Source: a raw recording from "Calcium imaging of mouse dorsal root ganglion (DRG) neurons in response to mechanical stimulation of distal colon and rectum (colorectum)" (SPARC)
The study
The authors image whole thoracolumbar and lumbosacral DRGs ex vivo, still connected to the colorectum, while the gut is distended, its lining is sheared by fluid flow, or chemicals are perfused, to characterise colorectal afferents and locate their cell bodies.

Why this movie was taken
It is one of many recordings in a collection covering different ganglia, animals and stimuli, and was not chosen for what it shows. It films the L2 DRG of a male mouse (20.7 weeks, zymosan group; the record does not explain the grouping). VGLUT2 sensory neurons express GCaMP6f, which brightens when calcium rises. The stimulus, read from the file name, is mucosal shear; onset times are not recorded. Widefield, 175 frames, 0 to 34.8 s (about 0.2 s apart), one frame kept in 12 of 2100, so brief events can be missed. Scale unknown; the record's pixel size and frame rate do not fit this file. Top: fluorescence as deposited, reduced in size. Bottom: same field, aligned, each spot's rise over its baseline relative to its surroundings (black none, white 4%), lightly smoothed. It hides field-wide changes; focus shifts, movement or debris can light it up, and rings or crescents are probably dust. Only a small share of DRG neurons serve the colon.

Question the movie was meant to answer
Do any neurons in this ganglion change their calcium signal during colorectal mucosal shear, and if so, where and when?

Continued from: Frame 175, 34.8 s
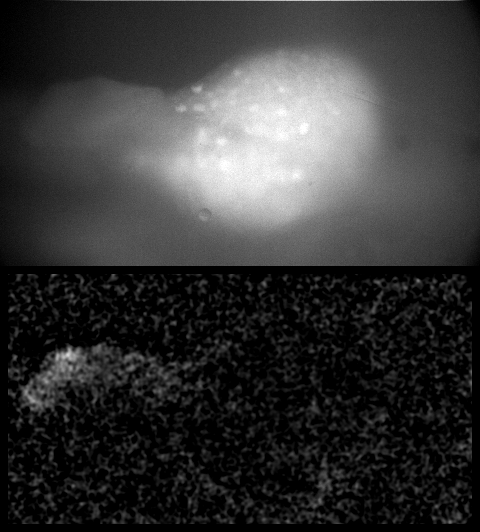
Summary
Colorectal afferents with cell bodies in the L2 ganglion can turn mucosal shear into spikes. If those spikes invade the soma, calcium enters and GCaMP6f brightens, then fades as calcium is cleared. Here most somata kept a steady glow, but one just inside the narrowing probably showed real calcium rises: a faint one at 13.8 to 14.6 s, a peak of 3 to 4% at 15.8 s fading over about a second, and a 2 to 3% rise from 21.6 s that peaked near 22.4 s and cleared by about 25 s. A mid-ganglion soma was raised more weakly from 23 s and is ambiguous. The whole field, including bath without cells, dimmed from about 7.0 s and recovered at 27.0 to 27.6 s, with partial brightenings near 12.2 and 17.4 s and another dip to 30.4 s. The neighbouring lobe, probably nerve or root, lost and regained its signal in step with this light, so it reports neither axonal calcium nor movement. Separately, the lower flank jumped and recoiled at 8.0, 9.4, 10.6, 12.4, 14 to 15.6, 17 to 18, 20 to 23 and 27 to 28 s, blurring its margin and a nearby soma at the strongest jumps. Small rises near the narrowing at 8, 12.4, 17, 18 and 27.4 s coincided with these jumps and are probably movement.

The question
The movie answers only partly. One neuron, just inside the narrowing, probably changes its calcium, at about 14, 15.8 and 22.4 s. Its rises recur in one place, stay compact, fade gradually, and do not follow the shifts, sharpness or brightness of the tissue around it. The same site stays quiet in a distension recording of this view. The mid-ganglion soma (about 21.2 s, then 23.0 to 28.0 s, and faintly at 33 s) is weaker evidence. The field-wide dimming from 7 to 27 s may mark the flow, since similar steps appear in three of four other shear recordings and not in one distension recording, but this is a guess. If so, the neuron's rises fall within the flow, seconds after it began. Without a recorded onset, no event can be tied to shear or to the colon, and weak, brief or deep responses could be missed.

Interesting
1. The candidate neuron brightens repeatedly instead of once. Repeated bursts during flow would suit a mucosal afferent, but ongoing activity unrelated to the gut is also possible; calcium entry is fairly likely, shear sensitivity unknown. In another shear recording of this ganglion, other somata brighten more strongly and fade over seconds, and two of them start before that recording's light step, so activity here need not be locked to flow. Full-rate imaging with recorded flow onset, repeated trials, and then cutting the connection to the colon would test it.

2. The lower flank moves in irregular bouts, sometimes reversing within 0.2 s. Flow or traction through attached tissue probably drives this, and stretching could itself excite axons or somata. Movement is near certain, excitation speculative. Blocking spikes with tetrodotoxin plus a blocker of resistant sodium channels, while the flow continues, would separate the two.

3. The neighbouring lobe's large signal follows the light in cell-free bath almost perfectly. A change in the fluid above the tissue or in illumination is likelier than any axonal or glial calcium, with high confidence that it is not neuronal but little about its cause. A calcium-insensitive reference dye and a lamp monitor would settle it.

